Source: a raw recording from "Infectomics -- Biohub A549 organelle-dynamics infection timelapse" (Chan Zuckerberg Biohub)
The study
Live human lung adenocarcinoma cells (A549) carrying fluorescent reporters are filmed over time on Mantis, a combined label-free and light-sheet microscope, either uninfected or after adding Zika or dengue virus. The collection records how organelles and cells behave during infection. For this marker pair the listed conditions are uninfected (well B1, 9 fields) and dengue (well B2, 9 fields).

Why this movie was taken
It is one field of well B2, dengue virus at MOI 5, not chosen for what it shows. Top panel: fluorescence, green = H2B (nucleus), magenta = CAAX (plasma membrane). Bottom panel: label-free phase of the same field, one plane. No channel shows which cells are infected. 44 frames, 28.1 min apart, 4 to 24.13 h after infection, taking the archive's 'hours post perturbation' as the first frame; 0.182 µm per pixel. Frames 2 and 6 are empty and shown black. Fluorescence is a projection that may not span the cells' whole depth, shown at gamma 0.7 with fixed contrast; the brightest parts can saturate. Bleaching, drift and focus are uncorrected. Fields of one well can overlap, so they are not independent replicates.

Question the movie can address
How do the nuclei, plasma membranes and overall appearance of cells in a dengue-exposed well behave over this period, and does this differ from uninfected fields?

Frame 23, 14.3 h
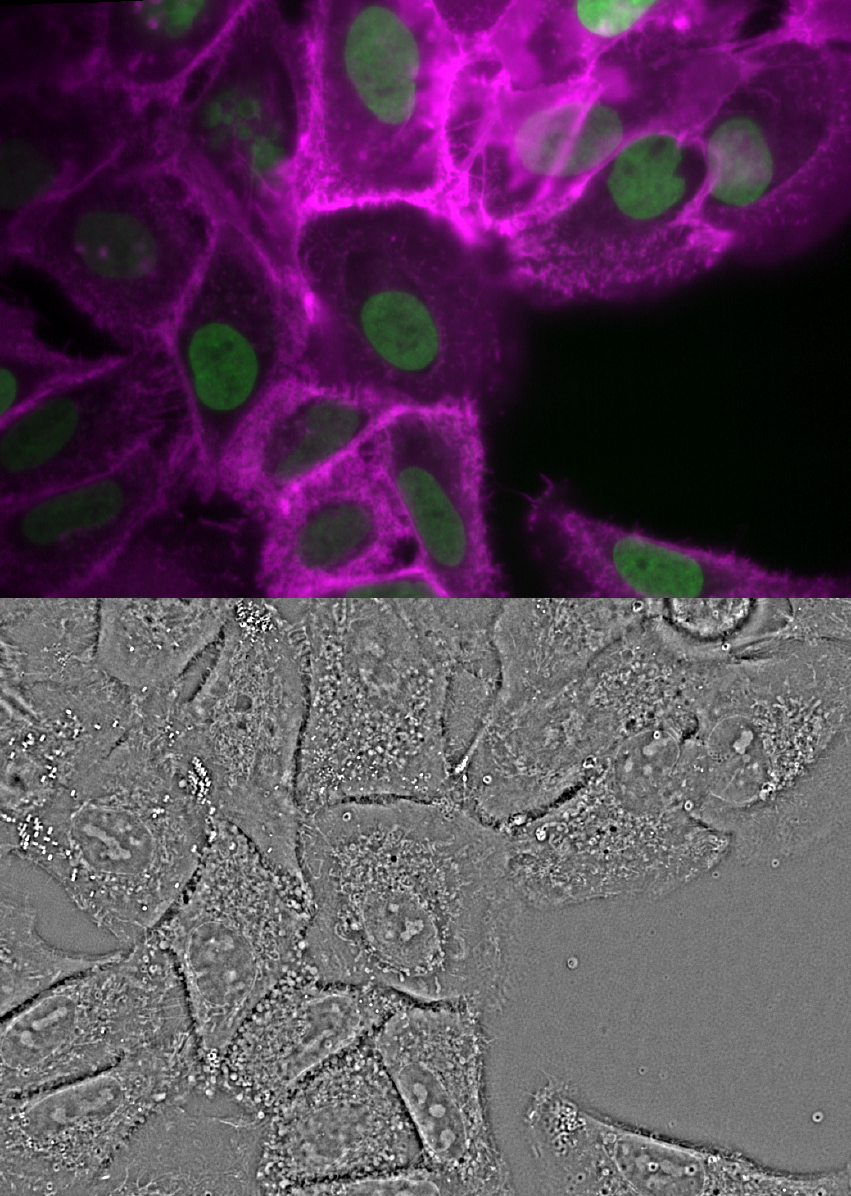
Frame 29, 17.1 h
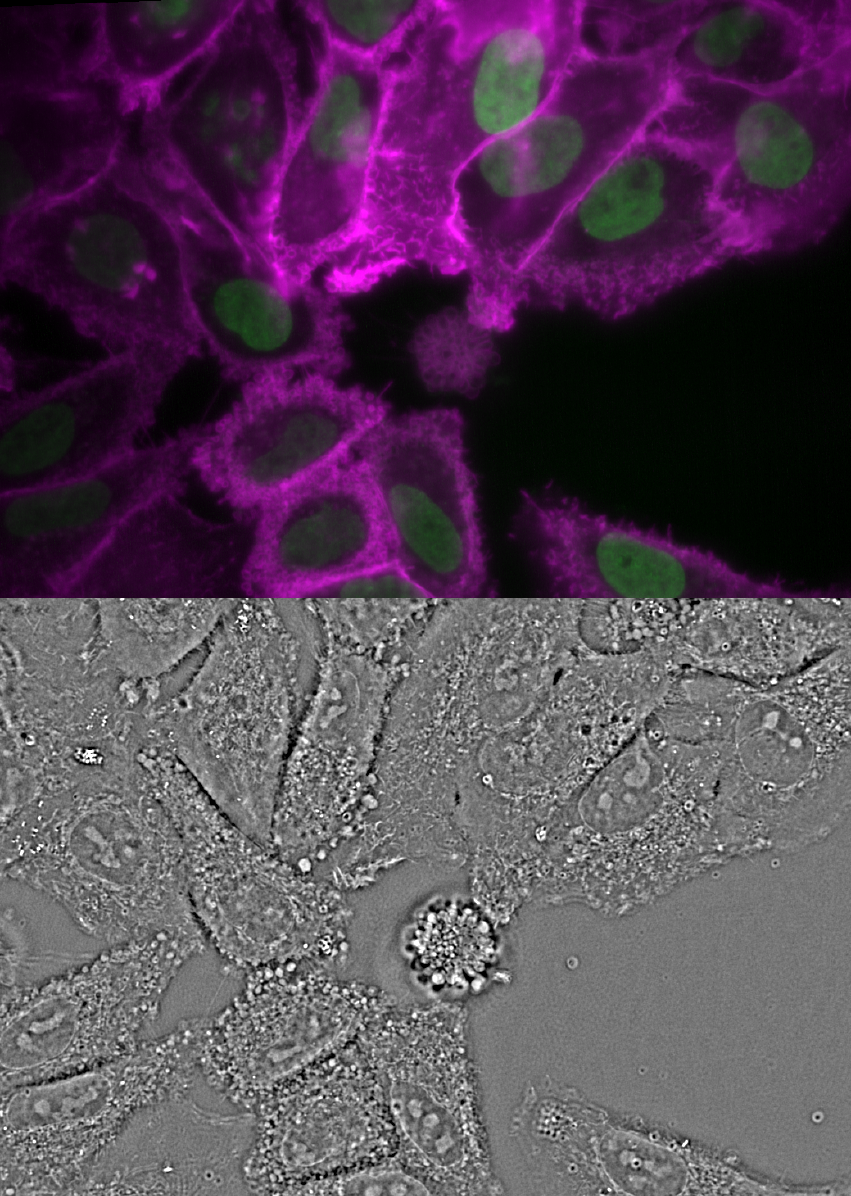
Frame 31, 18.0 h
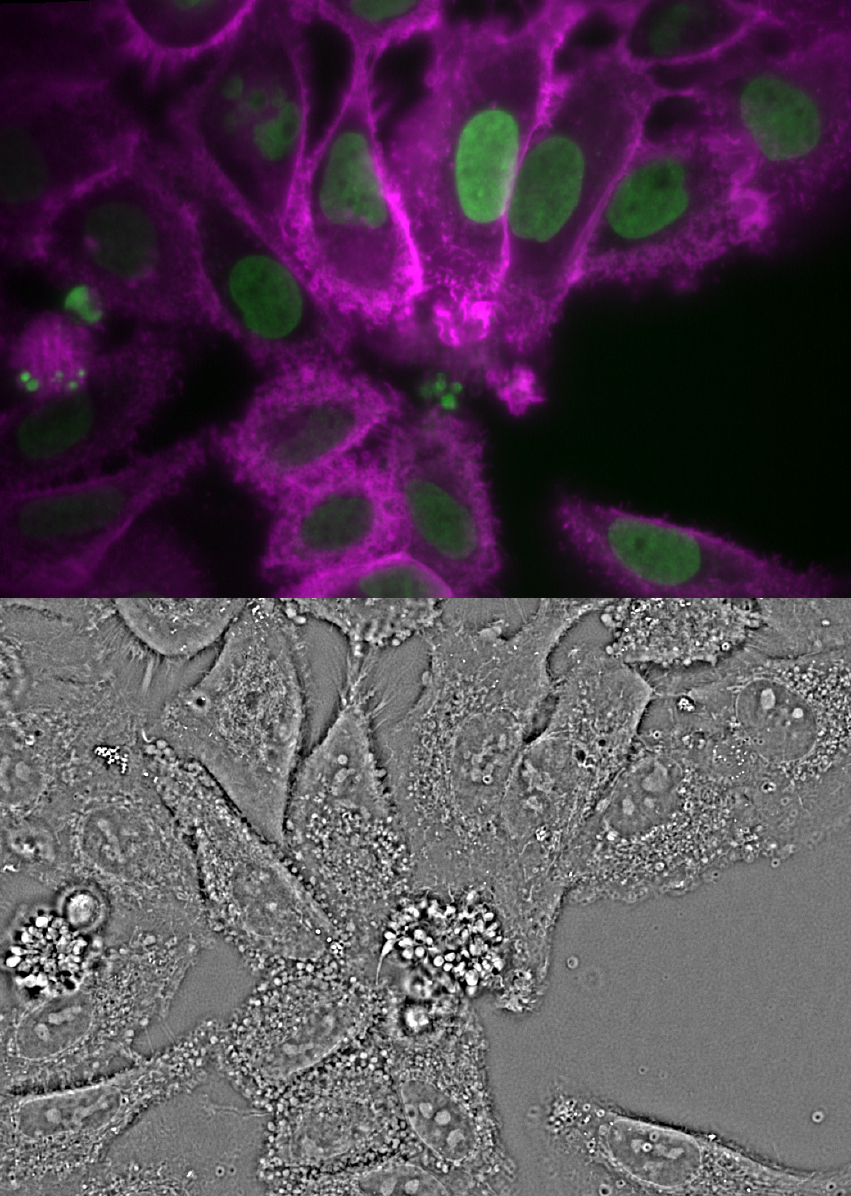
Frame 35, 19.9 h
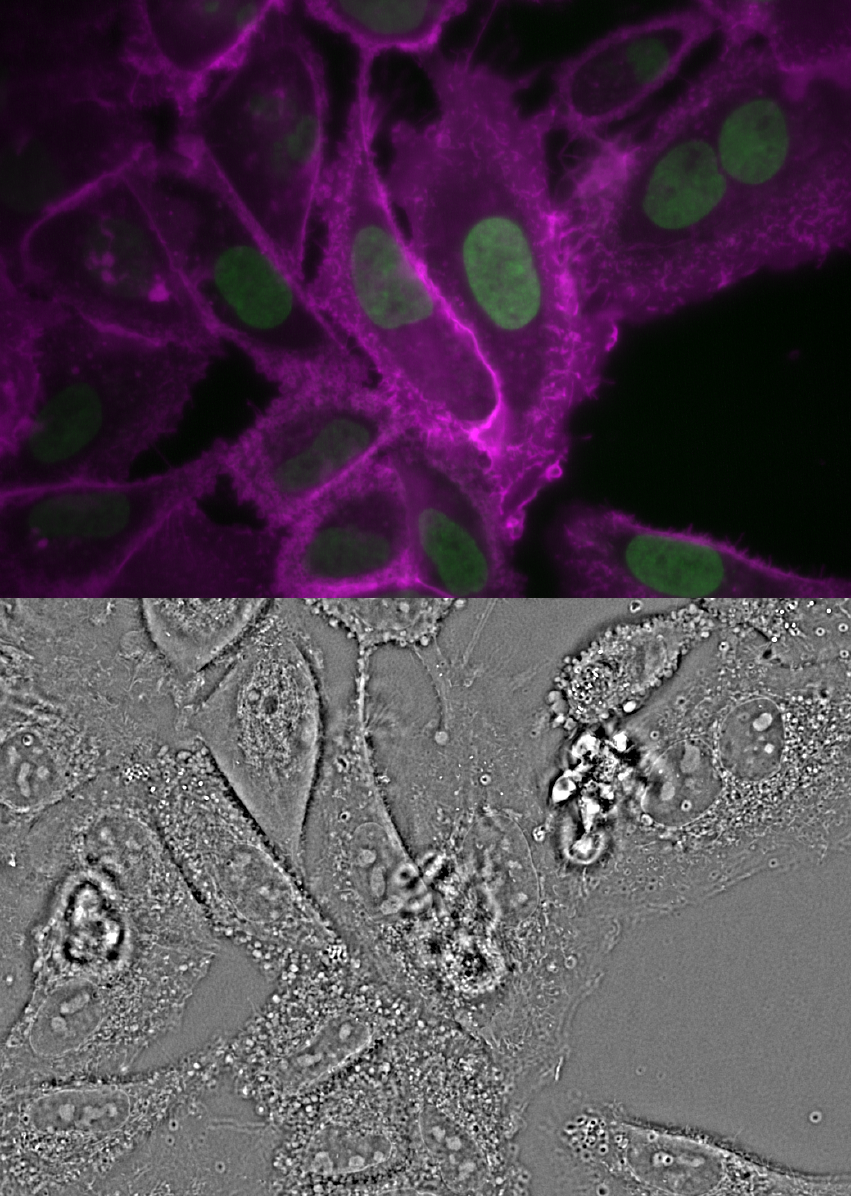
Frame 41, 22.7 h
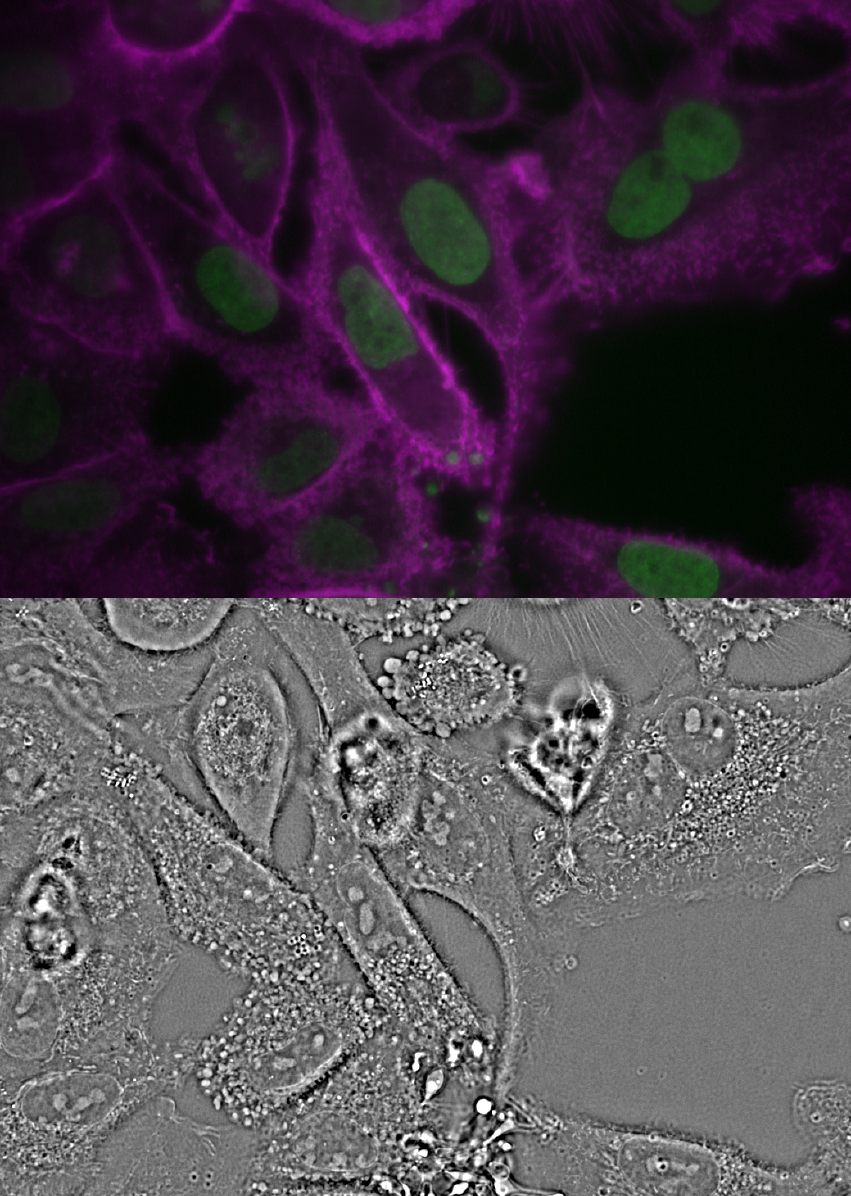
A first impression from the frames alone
The two later deaths of resident cells strike cells that had touched or lain beside the first corpse. The frames show the cell to the right of the brightest nucleus reaching the first corpse with a knob-tipped protrusion at 17.1-17.6 h. By 18.5 h that cell is a blebbed remnant. The right-hand island cell lies directly under the corpse margin and its H2B beads at 17.6-18.0 h, and is blebbed by 20.9 h. Death therefore passes between neighbours over hours, which the notes treat only as a count. Inference: local transfer of virus, death ligand or toxic debris could drive it. A shared infection time or crowding could give the same sequence. The bright-nucleus cell contacts the corpse most and survives, which argues against simple contagion.

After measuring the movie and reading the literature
No sign that dengue-well deaths spread by touch
In one dengue-exposed field two cells beside a dead neighbour later died, but in the four fields examined 21 of 25 cells next to a field's first dead cell or cells were not seen to die, and deaths were not significantly clustered, so spread by touch is not supported, although the sample is too small to exclude a weak effect.

The tests that would settle contagion could not be run: there is no infection or death-pathway marker, no blocking experiment, and true contact was not followed over time. What follows is a neighbour count, and it does not support contagion.

The sequence the first reader saw is largely there. A broad, thin cell collapses into a blebbed ball at 16.6 h; the cell right of the brightest nucleus collapses at 18.5 h and the right island cell at 20.9 h. Both later victims lay next to the first. A knob-tipped protrusion touches the corpse, but its owner is ambiguous, because a bright patch stays behind after the presumed owner rounds up. The bright-nucleus cell, with the corpse on or in it from frame 32, lives to the end. A further corpse enters from the left edge with no visible link to the first.

Does lying beside a corpse predict death? I annotated 14 deaths among 69 resident nuclei in four fields of the dengue well. Beside the first corpse or corpses of a field, 4 of 25 cells died later; elsewhere 4 of 38 (Fisher p=0.70; permutation p=0.36). Leaving out the main movie, which suggested the idea, it is 2 of 18 against 4 of 26. In the main field alone both later victims were among 7 neighbours out of 19 cells, about 12% by chance. In field 000001 three neighbours sit beside a corpse for 5.6 h without being seen to die, and in field 001001 a touching cell divides.

Some measurements lean the other way. Ordered neighbouring deaths number 5 against 3.6 expected (p=0.28). In field 002001 one cell dies 3.7 h after its neighbour and another about 6.5 h after an adjacent corpse formed. Two pairs of neighbours die within one frame, which suits a locally shared infection time better than slow transfer. None exceeds chance here, but power is low.

Eleven of 14 deaths fall between 16.6 and 20.4 h. No resident blebbing death was seen in two uninfected fields, though one shows a passing H2B-positive fragment. The simplest account, inferred, is a common window of death with some neighbours by chance (about 70%). Virus and well effects cannot be separated.

Fading and blank frames cannot create these deaths; projection could make overlapping cells look in contact. No paper accompanies the record. The nearest result opened is contact-dependent bystander apoptosis with HCV; ferroptosis, but not induced apoptosis, spread to neighbours in another study. Nothing new is established.

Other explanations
1. Locally shared infection time, kinship or crowding, about 18%. For: neighbours 4 and 9 (D21, same frame) and 2 and 3 (D01, one frame apart). Against: same-frame plus ordered adjacent pairs do not exceed chance (6 versus about 4.4 expected, p=0.25). Untested: no lineage or infection marker.

2. Death ligand or toxic debris from a corpse as the main driver, about 9%. For: lags of 1.9 and 4.2 h in the main movie and 3.7 h in D21; contact-dependent bystander apoptosis is published for HCV. Against: 21 of 25 neighbours not seen to die; the bright-nucleus cell and three D01 neighbours survive long proximity. Not excluded for individual cells.

3. Virus passed on from the corpse causing the second deaths, about 3%. Against: lags of 1.9-4.2 h, whereas the earliest annotated death came 13.4 h after exposure. Transfer of virus without death by 24 h would be invisible here.

4. Phototoxicity or a well effect. Two uninfected fields under the listed same layout and timing show no resident blebbing death, which argues against light alone. A well effect cannot be separated from virus. One uninfected field (000000) shows a transient bright H2B-positive granular object at frame 42, probably drifting debris, so that well may not be wholly free of dead cells.

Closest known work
Nearest opened: PMC5156923 (passages). HCV-infected hepatoma cells cause apoptosis in uninfected bystander cells, requiring cell-cell contact. Same: infection by a virus of the same family with death in contacting cells. Differs: other virus and cells, co-culture with separation, and a positive result; here corpse contact in time-lapse shows no significant excess.

PMC11947162 (opened, passages): ferroptosis spreads to adjacent cells, optogenetically induced apoptosis did not. Same question by distance, no virus; the mode of death here is unstained.

PMC3779319 (opened, passages): apoptotic cells induce further apoptosis through TNF in fly discs and mouse hair follicle. Differs: tissue and strong induction.

Listings only, not opened: PMC7150866 (interferon-dependent bystander apoptosis, La Crosse virus), PMC8024479 (review, flavivirus and apoptosis), PMC10837083 and PMC5712531 (engulfment of dying cells by epithelial neighbours).

Left as new: nothing established; only a small, inconclusive neighbour count for dengue-exposed A549.

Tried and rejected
Automatic corpse detection by local phase variance finds the large corpses seen by eye but also a stationary bright object in an uninfected field, and it misses the early frames of the first corpse in the main movie at its threshold (listed from frame 30). It served only to locate candidates; death frames were set by eye from phase and loss of the nucleus.

Three neighbour cut-offs with Delaunay adjacency: 230 px, contact deaths 2 of 17 versus 6 of 46 elsewhere (no excess); 280 px, 4 of 25 versus 4 of 38 (p=0.36); 330 px, 4 of 27 versus 4 of 36 (p=0.41). The 230 px cut-off misses some true neighbours, including one main-movie victim.

Not counted: a bubbly region in D01, frames 36-40, with no nucleus seen lost; the left-edge corpse in the main movie, whose cell was outside the field. A top-right nuclear pair in D11 was counted as one death.

Limits: nuclei placed from one frame per field; survivors not tracked individually to frame 44, so a missed death or exit is possible; one annotator who knew the hypothesis; whether fields overlap was not formally tested, so the four fields are not independent replicates; five of nine dengue fields not opened. Call budget used up, so no further test could be run.

